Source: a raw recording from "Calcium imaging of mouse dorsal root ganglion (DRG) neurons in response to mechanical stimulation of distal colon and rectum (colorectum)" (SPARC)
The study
The collection was made to characterize how sensory neurons serving the mouse distal colon and rectum respond to mechanical and chemical stimuli, and to map where they lie in thoracolumbar and lumbosacral DRGs.

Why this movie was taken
It is one recording of many, not chosen for what it shows, and may be uneventful. It shows the L1 DRG of mouse 20201009 (saline group), live ex vivo and still connected to the colorectum. VGLUT2 sensory neurons express GCaMP6f (brighter when calcium rises); widefield. The stimulus, read from the file name, is graded colorectal distension (15 to 60 mmHg); onset times are not recorded. Only a small share of the neurons serve the colon. Left: fluorescence as deposited, reduced in size. Right: the same field, aligned, showing each spot's rise over its baseline relative to its surroundings (black none, white 7%), lightly smoothed in space and time. It hides field-wide changes; focus shifts, movement or debris can light it up, and rings or crescents are probably dust. 175 frames, one in 7 of 1225, so brief events can be missed. No time stamps; complete recordings last about 30 to 35 s. Scale not recorded.

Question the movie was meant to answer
Do any neurons in this ganglion change their calcium signal during colorectal distension, and if so where and when?

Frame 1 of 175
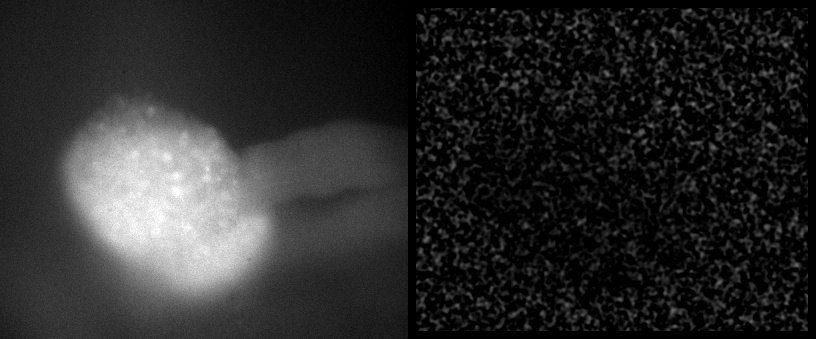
The L1 dorsal root ganglion holds the cell bodies of sensory neurons, each with one axon that splits into a branch to the periphery and a branch to the spinal cord. The ganglion is the bright oval, and the paler strands leaving one side are probably nerve or root, carrying such axons. Some somata stand out as bright spots, mostly toward the side facing the strands, while the rest merge into a haze of out-of-focus VGLUT2 neurons. Their resting brightness reflects GCaMP6f amount and depth as well as calcium, so a bright soma is not necessarily an active one.

Distending the colorectum should stretch mechanosensitive endings in its wall. In colonic afferents generally, this opens mechanically gated channels and triggers spikes that travel to the ganglion, where voltage-gated calcium entry at the soma brightens GCaMP. Graded pressure can separate low-threshold neurons from those needing stronger, potentially noxious stretch. Few L1 neurons serve the colon, so sparse, isolated responses would be expected.

For now the ganglion appears at rest: the change map shows only fine speckle, weaker over the bright ganglion where relative noise is lower, and no soma-sized rise. Whether distension has begun is unknown.

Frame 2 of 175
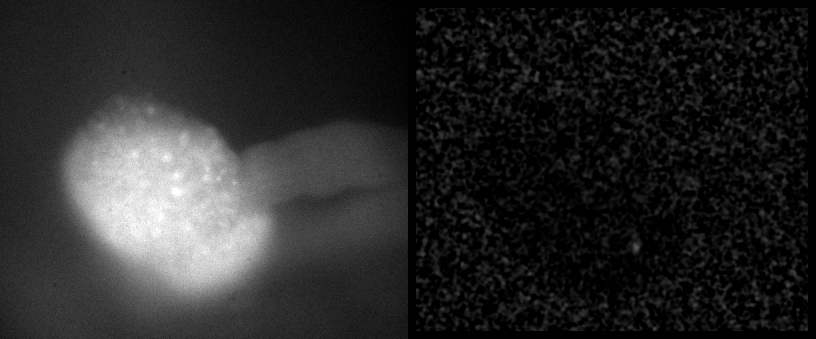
One spot inside the ganglion may be starting to raise its calcium, while the rest stays at rest. A small, compact rise, about the size of one of the visible somata, now stands slightly above the speckle in the change map. It lies in the smooth, hazy lobe next to where the lower strand leaves, a region where noise is low, and it was absent in the previous frame, about 0.2 s earlier if the recording lasts 30 to 35 s. No matching soma brightens clearly in the raw fluorescence.

If real, this could be a VGLUT2 neuron lying below the focal plane, with spikes admitting calcium at its soma faster than it is cleared. A single faint frame cannot separate that from noise or a drifting particle; a sustained rise at the same place followed by slow decay would favour a neuron. So early in the recording, spontaneous firing is as plausible as a response to distension.

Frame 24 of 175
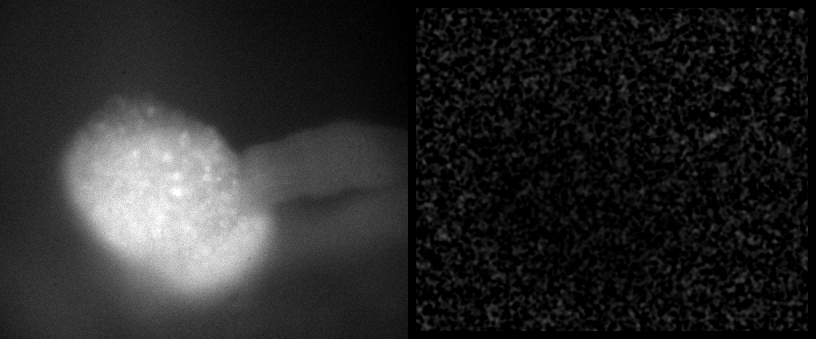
Two VGLUT2 neurons have probably fired briefly, and the ganglion is quiet again at 4 to 5 s. The candidate in the lobe beside the lower strand dipped, returned for about a second at the same place with a rise of about 2%, flickered once more and is now lost in the speckle. Its persistence and return make random noise unlikely, so a deep neuron firing a few spikes, with calcium cleared between them, is the better reading. A second compact rise, of 2 to 3%, appeared in the lower ganglion body at about 2.5 s and faded within about a second.

The ganglion and strands shifted slightly together at about 1.5 s, when other distension recordings of this series also shift but shear recordings do not, so a first pressure step probably began then. The lobe spot was bright before that shift, which favours spontaneous firing. The lower-body spot rose a little under a second after it and could be a brief response, but one event cannot show that.

The small streak near the upper edge of the upper strand lies among axons rather than somata, and slight tissue movement or noise explains it better than firing.

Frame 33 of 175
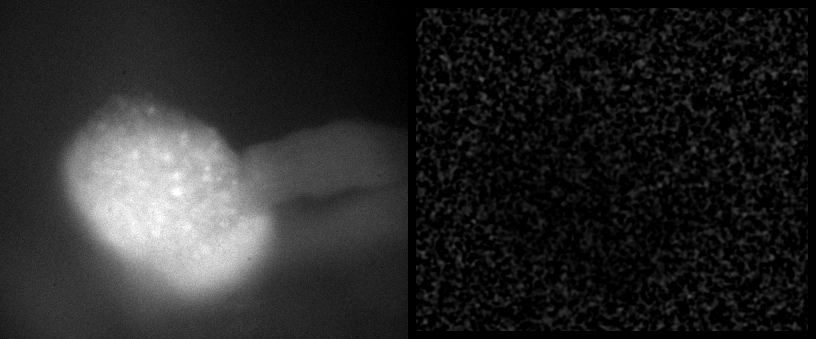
The ganglion remains quiet through roughly the sixth second, with no VGLUT2 neuron showing a calcium rise that outlasts the flicker between frames. The bright somata facing the strands keep their resting brightness, and neither the lobe candidate nor the lower-body spot has come back. The streak at the edge of the upper strand lingered for one more frame, then dissolved into speckle, as expected of noise or a slight tissue shift.

In the last frame the ganglion and strands shift back together, as if the presumed first pressure step, begun about 5 s earlier, has just been released. Five-second steps of 15, 30, 45 and 60 mmHg were used in a closely related preparation [PMC6513768], so this was probably the lowest, 15 mmHg. If so, no neuron in view held its calcium up through mild stretch. That does not make colonic neurons here insensitive: they may need more pressure, fire too sparsely to rise above the out-of-focus haze, or lie too deep to see.

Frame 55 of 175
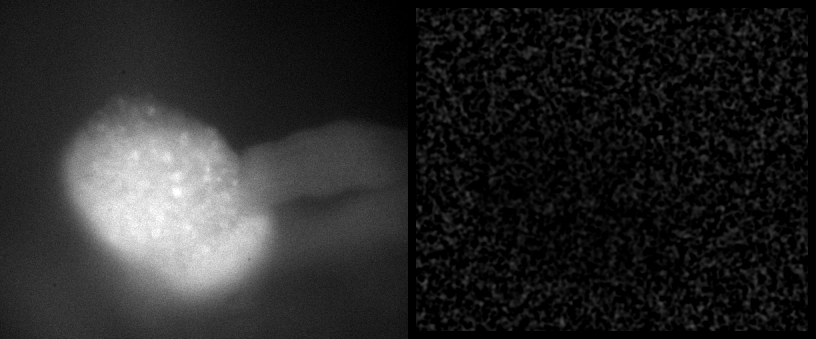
One VGLUT2 neuron near the ganglion's upper margin, among the small, dim somata away from the strands, has probably fired briefly. A faint, soma-sized calcium rise appeared there at about 10 s, reached about 3% within a frame or two, and sank back into the speckle within about a second. It is weak, but it stayed on one spot through several sampled frames, as calcium admitted by a few spikes would; alone it remains tentative.

The ganglion and strands shifted together at about 8 s, farther than at the first presumed step, and have held that position, so a second, stronger pressure step is probably in progress. The neuron's rise began about 2 s into that hold, which leaves either a delayed response to stretch or spontaneous firing open.

The resolved somata facing the strands keep their resting brightness, and the lobe and lower-body spots stay silent. In sensory somata generally, GCaMP6f signals outlast the spikes by a few tenths of a second or more, so repetitive firing in these well-focused cells should have been visible. Single spikes or activity in deeper cells cannot be excluded.

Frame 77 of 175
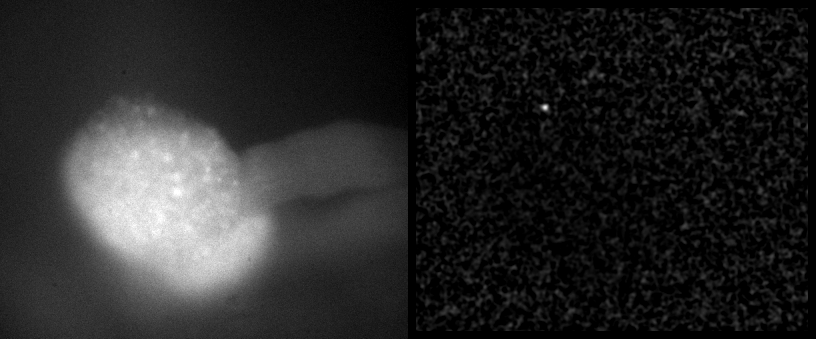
The VGLUT2 neuron near the ganglion's upper margin is now clearly firing. Its first faint rise had vanished by about 11.5 s; calcium began to climb again on the same spot at about 12 to 12.5 s, held for some 2 s, dipped briefly, and is now at its strongest so far, about 3 s after this second rise began.

This persistence makes random noise unlikely. Rise, partial fall and renewed rise suggest bursts of spikes, with calcium entering through voltage-gated channels faster than it is cleared, then partly recovering between bursts. Neighbouring cells stay quiet, and the small movements of the ganglion are too slight to create a rise of this size.

Those movements suggest how firing relates to pressure. The ganglion shifted back at about 13 s and forward again at about 14.5 s, probably the end of the second step and the start of a third. The neuron began climbing before the release, stayed active through the gap, and peaked again just under a second after the third onset. The latest burst could therefore be a response to stretch, but firing through the unloaded interval means stretch alone does not explain the cell.

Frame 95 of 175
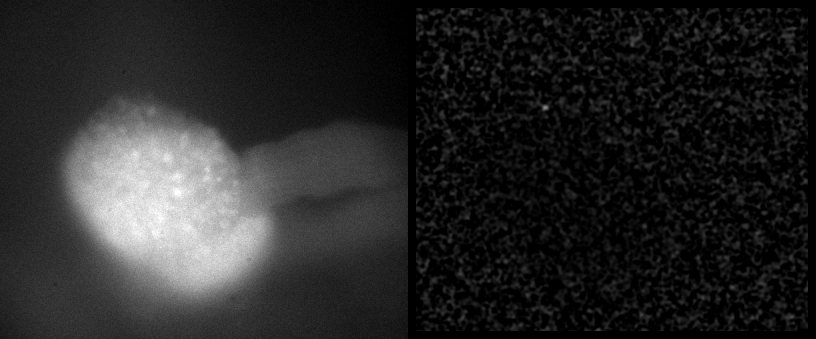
The VGLUT2 neuron near the upper margin ended its discharge, cleared its calcium and has begun to fire again. Its signal stayed strong for nearly a second, declined over the next second or so, and was lost in the speckle about 2 s after the previous note. It stayed undetectable for only about half a second, then a weaker, compact rise returned at the same place and has now lasted about 0.6 s.

A fall spread over a second or more fits GCaMP6f fading as pumps, exchangers and internal stores remove calcium while spiking slows and stops. Return to one fixed spot makes a drifting particle less likely, and the still-quiet neighbours argue against tissue movement.

The ganglion has kept the shifted position it took at the presumed third pressure step, so the stretch was probably held throughout. A burst soon after onset that fades under a held stretch could be adaptation, but the return of firing without any new shift could not. A colonic contraction against the load or spontaneous bursting would each explain it. No other neuron has joined, so there is no sign of wider recruitment.

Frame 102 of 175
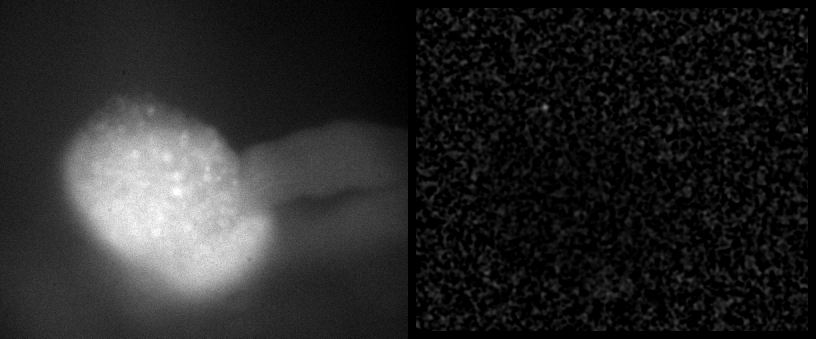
The VGLUT2 neuron near the upper margin has entered a second long active period: its returning calcium rise has now persisted for about 2 s. The signal stays on the same soma-sized spot in every frame, looks strongest about 0.7 s into the interval, dims, and is still present now, weaker than the peak of the first period.

One brief discharge would probably have faded within this time, so the cell is probably still firing often enough for calcium entry to roughly match clearance. The small ups and downs are close to the noise and need not be separate bursts.

The ganglion and strands shifted back early in this interval, so the presumed third pressure step has probably ended, yet the neuron keeps firing with no clear drop. Continued firing after unloading argues against a simple stretch receptor that follows wall tension. An after-discharge, a contraction of the emptied colon or spontaneous excitability would fit better. No other soma joins in.

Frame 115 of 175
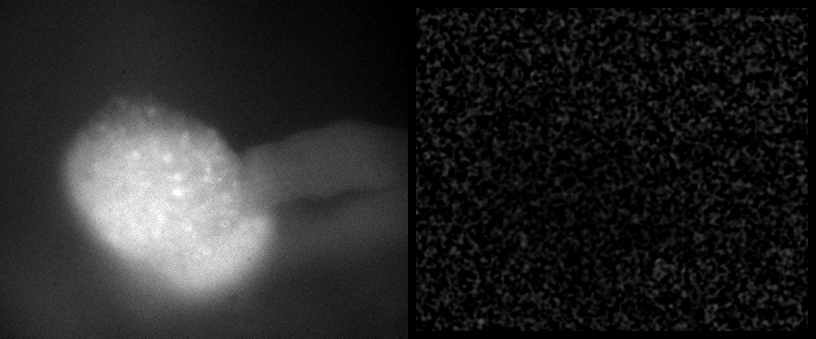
The VGLUT2 neuron near the upper margin has ended its second long active period and is back at rest. Its calcium rise sharpened briefly 0.2 to 0.4 s into the interval, then weakened, and was lost in the speckle by roughly 1.3 s. It has been essentially undetectable for about the last second. The brief sharpening suggests a few more spikes before firing stopped, and the fall again fits GCaMP6f fading as calcium is cleared. The period lasted about 3 s, shorter than the first.

The cell fell silent just as the ganglion and strands made their largest shift so far, probably the onset of a fourth and strongest pressure step. A neuron driven by wall tension should have fired harder, so its silence weakens the case for a direct response to stretch, although a fatigued or strongly adapted ending could also fail.

No other soma clearly joins in. A faint, grainy patch comes and goes at the ganglion edge beneath the lower lobe, but it is broader than a soma and barely above noise, so slight tissue movement or a focus change is likelier than firing.

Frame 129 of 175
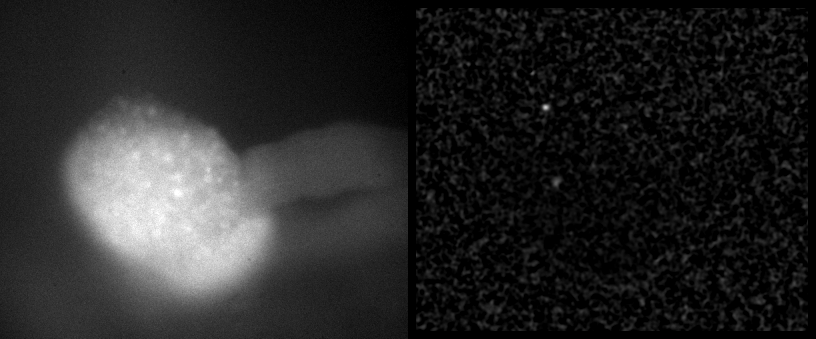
The VGLUT2 neuron near the upper margin has entered a third long active period, and a second neuron is probably joining it. The first cell was quiet for almost another second, then its calcium signal reappeared faintly, hovered above the speckle for between 1.5 and 2 s, and has now jumped sharply within about 0.2 s. That sequence suggests a few spikes at first, then a faster burst bringing calcium in well ahead of clearance.

Over the last few tenths of a second a weaker, slightly broader rise has grown in the middle of the ganglion body. A deeper VGLUT2 soma would look blurred and weak like this, because out-of-focus haze dilutes its fractional change. It must persist to count.

The ganglion has kept its shifted position throughout, so the presumed strongest pressure step is probably still held, and movement does not explain the two rises. The first cell resumed nearly 3 s into the hold and jumped nearly 5 s in, too late for a direct response to pressure onset. A slower shared drive, such as a colonic contraction against the load, would fit the paired rises, but coincidence between spontaneous bursts remains possible.

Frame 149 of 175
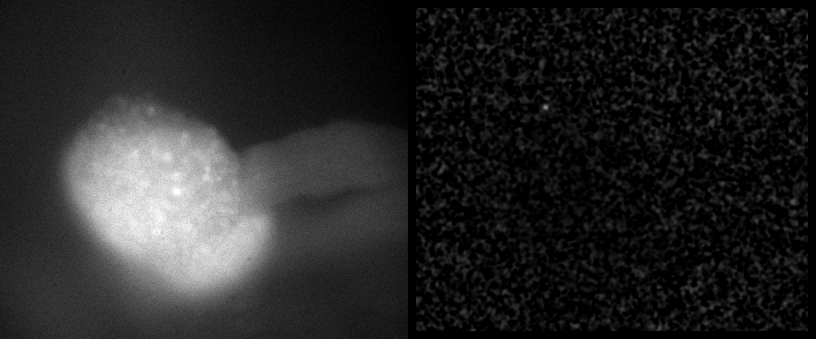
The VGLUT2 neuron near the upper margin ended its third active period, fired its strongest burst yet, and is now clearing that calcium. Its signal held for about 0.6 s, sank almost to the speckle by about 1.3 s, and was strong again 0.6 to 0.8 s later. It peaked at the top of the scale within another half second, then faded over more than a second to the weak rise still present. The climb was faster than the fall, as expected when a spike burst drives rapid calcium entry and slower clearance follows.

The blurred rise in the ganglion body stayed clear for about a second and faintly visible for almost another, so a deeper neuron is now credible. It declined alongside the first cell but stayed undetectable during the stronger burst.

The ganglion and strands shifted back at the start of the interval, probably the release of the fourth pressure step, and have not stepped again. Both cells were already rising just before that release, so it did not start their paired activity. The strongest burst came nearly 2 s after it with no new step. Wall tension cannot simply explain that burst; a contraction of the unloaded colon, an after-discharge or spontaneous bursting could.

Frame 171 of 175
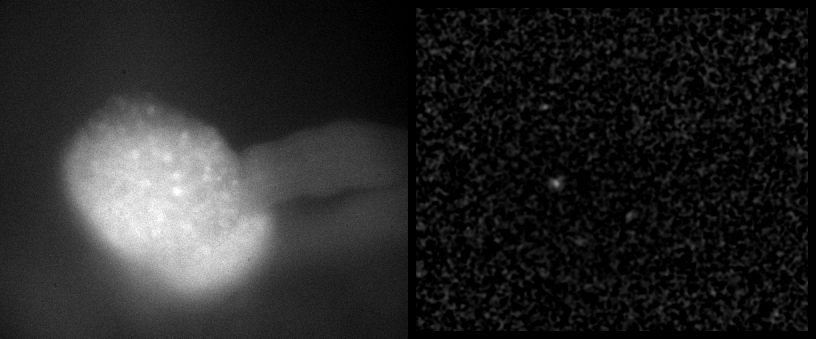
The two VGLUT2 neurons have risen together a second time, then diverged. The cell near the upper margin finished clearing its strongest burst within about 0.8 s, and both stayed at or near the speckle until at least 2 s into the interval. Within the next 0.7 s or so the upper cell jumped to a strong rise, and the blurred spot in the middle of the ganglion body reappeared. The upper cell has since faded, while the deeper one has grown to its brightest yet.

Its return makes a real neuron below focus much more likely, and the opposite time courses argue against a focus shift. The upper cell probably fired a brief burst, while the deeper one kept firing.

No step in the position of the ganglion accompanies these rises, which begin more than 5 s after the presumed last release, so a new pressure step is an unlikely cause. Two paired onsets still allow a shared input, such as a colonic contraction, with the upper cell adapting faster. This remains a guess, since the upper cell also bursts alone. A faint spot near the lower strand's exit has yet to prove itself.

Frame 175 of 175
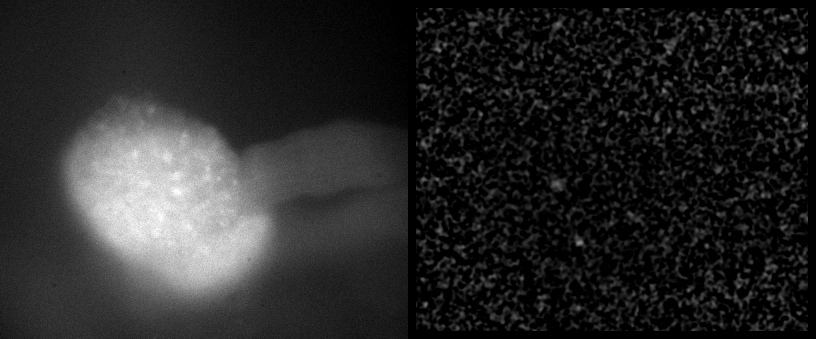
A neuron in the lower ganglion body is probably firing as the recording ends. Its compact, soma-sized calcium rise grew from a faint trace over about 0.6 s and is still present, as expected if spikes bring calcium in faster than it is cleared. It lies exactly where a weaker rise flashed at about 2.5 s, so this is probably the same cell active again rather than a new recruit. The upper-margin cell briefly strengthened again, suggesting a few more spikes, then weakened; the final frame is noisier, so its last drop is less certain. The deeper mid-body neuron held its signal before dimming. The faint spot near the lower strand's exit did not persist, so it was probably noise.

Overall, one neuron burst repeatedly from about 10 s, a mid-body neuron probably fired twice later, and the lower-body neuron probably fired once early and once at the end, while most of the ganglion stayed quiet. The shifts of the ganglion suggest four pressure steps that ended several seconds ago, yet all three cells are active now. This is not the orderly recruitment expected of stretch receptors with rising thresholds; spontaneous firing or a delayed drive such as colonic contraction fits better.

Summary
Sensory neurons in the L1 ganglion have axons running to the periphery and spinal cord. In colonic afferents generally, wall stretch opens mechanically gated channels; the resulting spikes reach the soma, where calcium enters and brightens GCaMP6f. The ganglion and strands made small joint shifts that probably mark four growing pressure steps: frames 8 to 32, 40 to 64, 73 to 97 and 106 to 129. Other distension recordings of the series shift at many of the same moments, and two shear recordings do not. Each full hold lasts about 25 frames; if these are the 5 s steps used in a related preparation [PMC6513768], frames are 0.2 s apart and the recording lasts 35 s.

On that scale, a deep spot in the lower lobe was active in the first 2 to 3 s, and a lower-body neuron rose briefly at about 2.5 s. A neuron near the upper margin rose weakly at about 10 s, then was active at about 12 to 17 s, 18 to 21 s and 24 to 27 s. Its strongest burst followed at 28 to 30 s, and another began at about 32 s. A blurred, probably deeper mid-body neuron rose with it at about 25 to 27 s and again from 32 s, outlasting it that time. The lower-body neuron rose again in the last second. Most of the ganglion showed no local response.

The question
The movie answers this partly. One neuron near the upper margin very probably changed its calcium repeatedly: frames 52, 77, 95, 129 and 141 show it active at one fixed spot, against quiet maps in frames 1 and 33. A mid-body neuron probably responded twice, as frames 129 and 171 show. A lower-body neuron is less certain, but frames 14 and 174 show rises at the same place. The lobe spot of frames 2 and 9 is tentative, and it began before the first presumed step.

These neurons were active during the recording, but their firing does not follow the presumed pressure. The upper-margin neuron fired through the gap between the second and third steps, fell silent early in the fourth and largest, and burst most strongly nearly 2 s after its release. The movie therefore does not show a response caused by distension. Spontaneous firing, after-discharge or colonic contraction remain possible, and step timing is itself inferred from movement. Silent cells may be non-colonic, below threshold or too deep to detect.

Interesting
1. The upper-margin neuron fires in separate bursts, with its signal returning to or near the speckle between them. I am fairly sure of the repetition and of the poor match to the presumed steps, but not of the cause: spontaneous bursting or contractions could each produce it. Recording pressure and colon movement together, with undistended controls and repeated distensions, would separate these.

2. The upper and mid-body neurons twice rose almost together, first at the very end of the fourth presumed step and then more than 5 s after it, yet the second time the upper faded while the deeper one grew. They could share an input but differ in adaptation. Confidence is low: there are only two pairings, and the upper cell also bursts alone. Repeated steps at full frame rate would test the timing; recording spikes would separate firing from calcium clearance.

3. The active spots are scattered, and none is among the brightest resting somata. If they are colonic, such afferents may be dispersed in L1, and resting brightness may be a poor guide to activity. Confidence is low with so few cells. Retrograde tracing from the colon and optical sectioning could test this.

